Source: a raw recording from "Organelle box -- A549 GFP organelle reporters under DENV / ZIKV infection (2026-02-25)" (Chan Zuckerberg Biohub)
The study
Live A549 human lung adenocarcinoma cells, each well carrying one GFP-tagged organelle marker (EDC4, MAP1LC3B, NCLN, ATP1B3 or GOLGA2), were imaged in 3D every 6 h on a spinning-disk confocal. Each marker was filmed in two uninfected wells, one Dengue-infected well and one Zika-infected well.

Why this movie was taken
It is one of 9 fields from the Zika well (D2) of the MAP1LC3B line, part of a systematic collection for comparing organelles with and without infection; it was not chosen for what it shows. Left: GFP-tagged MAP1LC3B, a marker for autophagosomes, as a maximum projection that may not span the whole cell depth (gamma 0.7; brightest parts can saturate). Right: label-free phase, one plane, reconstructed from brightfield. 0.352 µm per pixel. Four frames, at 0, 6, 12 and 18 h after the first; filming began a few hours after virus was added (exact delay and dose not given). No channel reports which cells are infected. Cells can move, divide or detach unseen between frames. Bleaching, drift and focus are uncorrected, and fields of one well may overlap.

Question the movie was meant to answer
Do the distribution and brightness of GFP-MAP1LC3B, and the cells' appearance in phase, change over 18 h in a Zika-exposed well, and if so how, compared with uninfected and Dengue wells?

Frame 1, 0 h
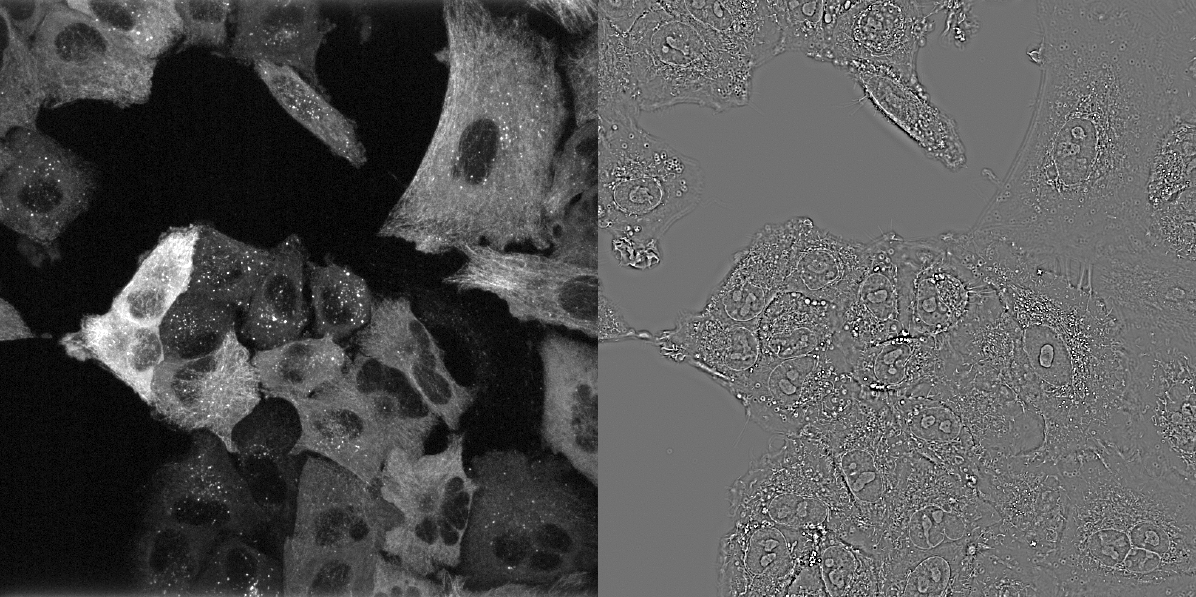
These A549 cells are running autophagy at different levels, and GFP-MAP1LC3B reports it in two forms. Unlipidated LC3B is spread through the cytoplasm. When autophagy starts, LC3B is joined to phosphatidylethanolamine on the growing autophagosome membrane and concentrates into puncta, until fusion with lysosomes degrades the cargo and acid quenches the GFP. Puncta therefore reflect a balance of formation and clearance, so their number alone does not measure flux.

In several neighbouring cells of the central island, the cytoplasmic pool is low and many discrete puncta, probably autophagosomes, cluster around the nuclei. Adjacent cells hold a much brighter diffuse pool, which could hide puncta, and some show fine filaments that fit LC3B's known binding to microtubules. One large spread cell, plain in phase, has almost no GFP, so expression itself varies. Phase shows mostly attached, flat cells with clear nucleoli and granular cytoplasm, a few with lobed or multiple nuclei, and no widespread rounding.

In other work, Zika replicates on remodelled ER and its NS4A and NS4B proteins can induce autophagy by dampening Akt–mTOR signalling. Here virus was added hours ago, but nothing identifies infected cells, and basal autophagy could explain these puncta. The test is whether this mixed starting state shifts over 18 h.

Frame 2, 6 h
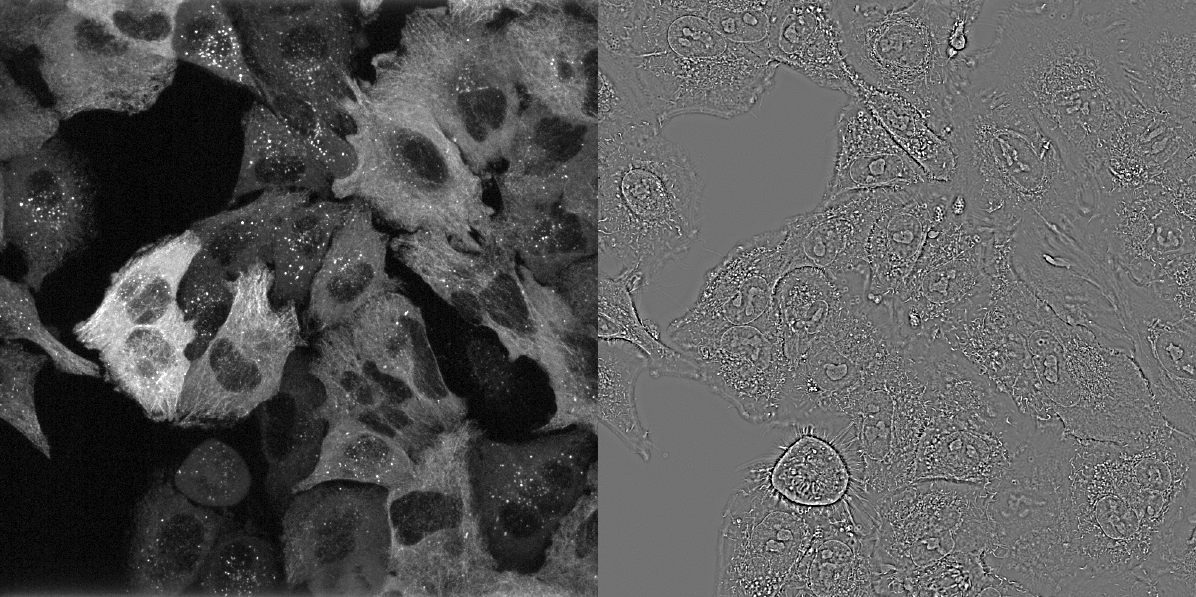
The cells remain motile and mostly keep their individual autophagy states, with only a modest gain in LC3B puncta. Over 6 h, spreading and migration close much of the gap between the central island and the cells above it, and cells cover about 74% of the field instead of 60%. The two brightest cells now form a broader, flatter edge, so the substrate adhesion and cytoskeletal remodelling needed for movement are intact.

Low-pool cells hold many GFP-MAP1LC3B puncta around their nuclei, and some have gained them: the cell at the left margin and a multinucleate cell at the lower right, each probably the same as at 0 h, show nearly twice as many. The bright pair stays mostly diffuse and filamentous. Puncta per cell area rise by roughly a fifth across the field, partly because punctate cells have moved in. The barely expressing cell shows a few faint puncta, so it probably makes autophagosomes too, with little reporter to mark them. Faster formation or slower clearance could explain the gain, but neither is measured here.

One cell below the island has rounded up, leaving retraction fibres on the substrate. Its GFP is spread through the cell with no clear dark nucleus, which fits mitosis after nuclear envelope breakdown, and it still holds a few dozen small, mostly dim puncta, so LC3B-marked membranes have not been cleared. Early death is less likely without blebbing, but only daughters would settle it. Nothing here yet points specifically to Zika.

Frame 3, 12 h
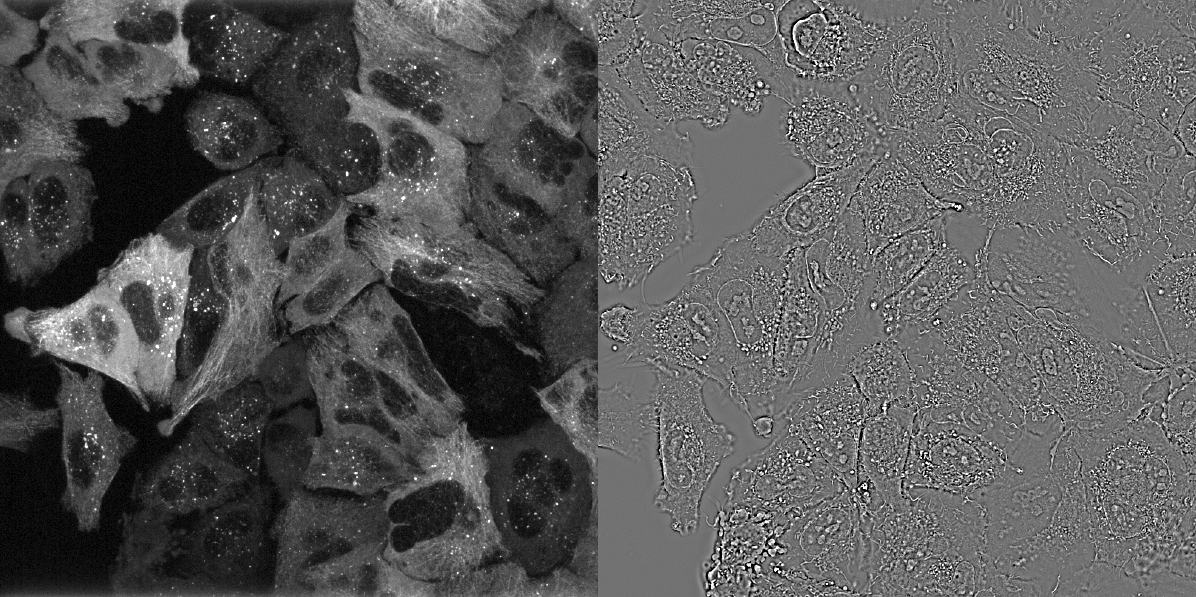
Some cells have shifted LC3B from the cytoplasmic pool onto membranes. The two brightest cells, almost certainly the same pair as at 6 h, were mostly diffuse and filamentous; they now hold many large GFP-MAP1LC3B puncta around their nuclei, with about twice as many bright spots and a somewhat dimmer diffuse pool. Several low-pool cells also show larger or clustered puncta. An elongated neighbour stays filamentous with few puncta, and puncta per cell area have barely risen across the field, so the response is cell by cell, and a focus change alone is an unlikely cause. More LC3B lipidation or slower lysosomal clearance could each produce this. Zika could drive either, but so could nutrient depletion or crowding.

The first large vacuole-like compartment has also appeared. In a puncta-rich cell at the upper edge, a phase-clear, GFP-poor crescent wraps the nucleus and seems to press on it. It has no continuous LC3B rim, so a swollen ER or endosomal compartment is more likely than a giant autophagosome, though no marker identifies it.

The bright pair and its neighbour have narrowed into tapered ends, two with bulbous tips, probably retracting tails. Most cells remain spread, but one at the lower edge is coarsely granular in phase with little GFP, possibly stressed or dying. The rounded cell is gone, and flat cells occupy its place; respreading after mitosis fits, but daughters cannot be traced.

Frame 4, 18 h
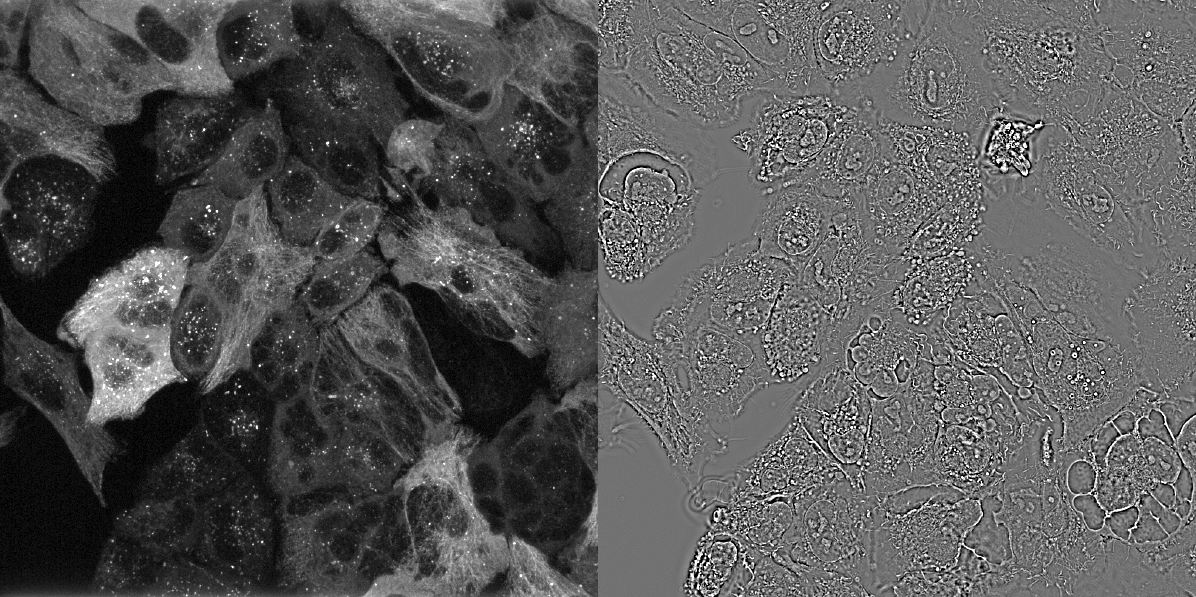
Some cells are now remodelling their internal membranes severely. A cell at the lower right, probably the flat, puncta-rich, multinucleate cell seen there at 12 h, is crowded with large phase-clear vacuoles around its nuclei, one of them about 10 by 12 µm. They exclude GFP-MAP1LC3B and lack bright LC3B rims, so they are unlikely to be enlarged autophagosomes, and the cell has lost more than half of its puncta. Smaller vacuoles appear in a few central cells, and a cell at the left margin has a large crescent-shaped clear compartment like the one at the upper edge at 12 h, which is no longer evident in the cell now there. In other work, Zika swells ER into vacuoles in a paraptosis-like death (PMC6971992), which fits, but swollen endosomes or general stress could look similar without an ER or viral marker.

Near the upper right, one cell has shrunk into a dense, spiky body, probably dying. It lies where a bright, puncta-rich cell was spread at 12 h and may be that cell. The bright pair has drawn in its long tail but keeps its many puncta, so that LC3B shift lasted, while the elongated neighbour stays mostly filamentous. Puncta now rise across more of the field, by about 30% per cell area since 12 h. Most cells remain attached. Two uninfected fields at this time show no vacuole-packed or shrunken cell, while another Zika field shows similar vacuoles and two show shrunken cells. This favours Zika as the cause without proving that these particular cells are infected.

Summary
These A549 cells balance autophagosome formation against lysosomal clearance. Lipidated LC3B marks the membranes as puncta, while unlipidated LC3B stays in the cytoplasm and partly along filaments, probably microtubules. At 0 h the cells already differed: low-pool cells held many perinuclear puncta, while brighter ones were mostly diffuse or filamentous. By 6 h the cells had spread and migrated into much of the open space, and some low-pool cells had gained puncta. One had rounded, probably for mitosis, but no daughters could be traced. At 12 h the brightest pair had gained large perinuclear puncta, so LC3B had probably moved onto membranes cell by cell, and one cell at the upper edge held a large clear compartment against its nucleus. The pair kept its puncta at 18 h. By then one cell was packed with large vacuoles, others had smaller vacuoles or one large clear compartment, and another had shrunk into a dense, probably dying body. Most cells stayed attached. Infection was never shown directly, and puncta do not reveal flux.

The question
Yes, distribution and phase appearance both changed. Puncta per cell area rose by about 60% over 18 h here, and by about 65% and 35% in two other Zika fields. In two uninfected fields, one from each well, they stayed level or fell by about a quarter; one Dengue field rose by about 30%. The bright pair changed most visibly, between 6 and 12 h, but many cells stayed diffuse or filamentous. Mean GFP fell by about 13%, much as in uninfected fields (10–15%), so bleaching or changing expression explains it as well as Zika does. In phase, large clear compartments began by 12 h and were severe in one cell at 18 h, with one shrunken cell. Another Zika field also has vacuolated cells, and both have shrunken ones; the uninfected fields have no vacuole-packed or shrunken cell at 18 h, and the Dengue field shows at most a few small clear compartments. This favours Zika over crowding or imaging alone, since the uninfected cells also grew crowded and were filmed the same way. It rests on a single Zika well and few fields, so well-to-well differences remain possible.

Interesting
1. The vacuolated cell's large compartments exclude LC3B and lack LC3B rims, and its puncta fell from about 43 at 12 h in the probable same cell to about 18. Swollen ER or endosomes are more likely than enlarged autophagosomes; Zika is known to cause ER-derived vacuoles (PMC6971992). I am confident of the vacuoles, unsure of their origin. ER and endosome markers, viral envelope staining and denser time-lapse would test this.

2. The bright pair gained puncta while its elongated neighbour stayed mostly filamentous. The difference could reflect infection, reporter level or local stress. The contrast is fairly clear, its cause unknown. In fetal neural stem cells, Zika NS4A and NS4B induce autophagy through Akt–mTOR, but other neural work reports the opposite (PMC8538649). Bafilomycin treatment with a tandem mCherry–GFP–LC3 reporter would separate formation from blocked clearance, and viral staining would link it to infection.

3. GFP-LC3B filaments look more prominent in several cells at 18 h, one of which also holds bright puncta. Line-like signal rose modestly in all three Zika fields and fell slightly in the uninfected and Dengue fields, although filaments are common in uninfected cells too. Microtubules may be bundling or binding more LC3B, though cell edges, shape or focus could contribute. My confidence is low to moderate. Tubulin co-labelling, nocodazole and a lipidation-deficient LC3B mutant would test this.

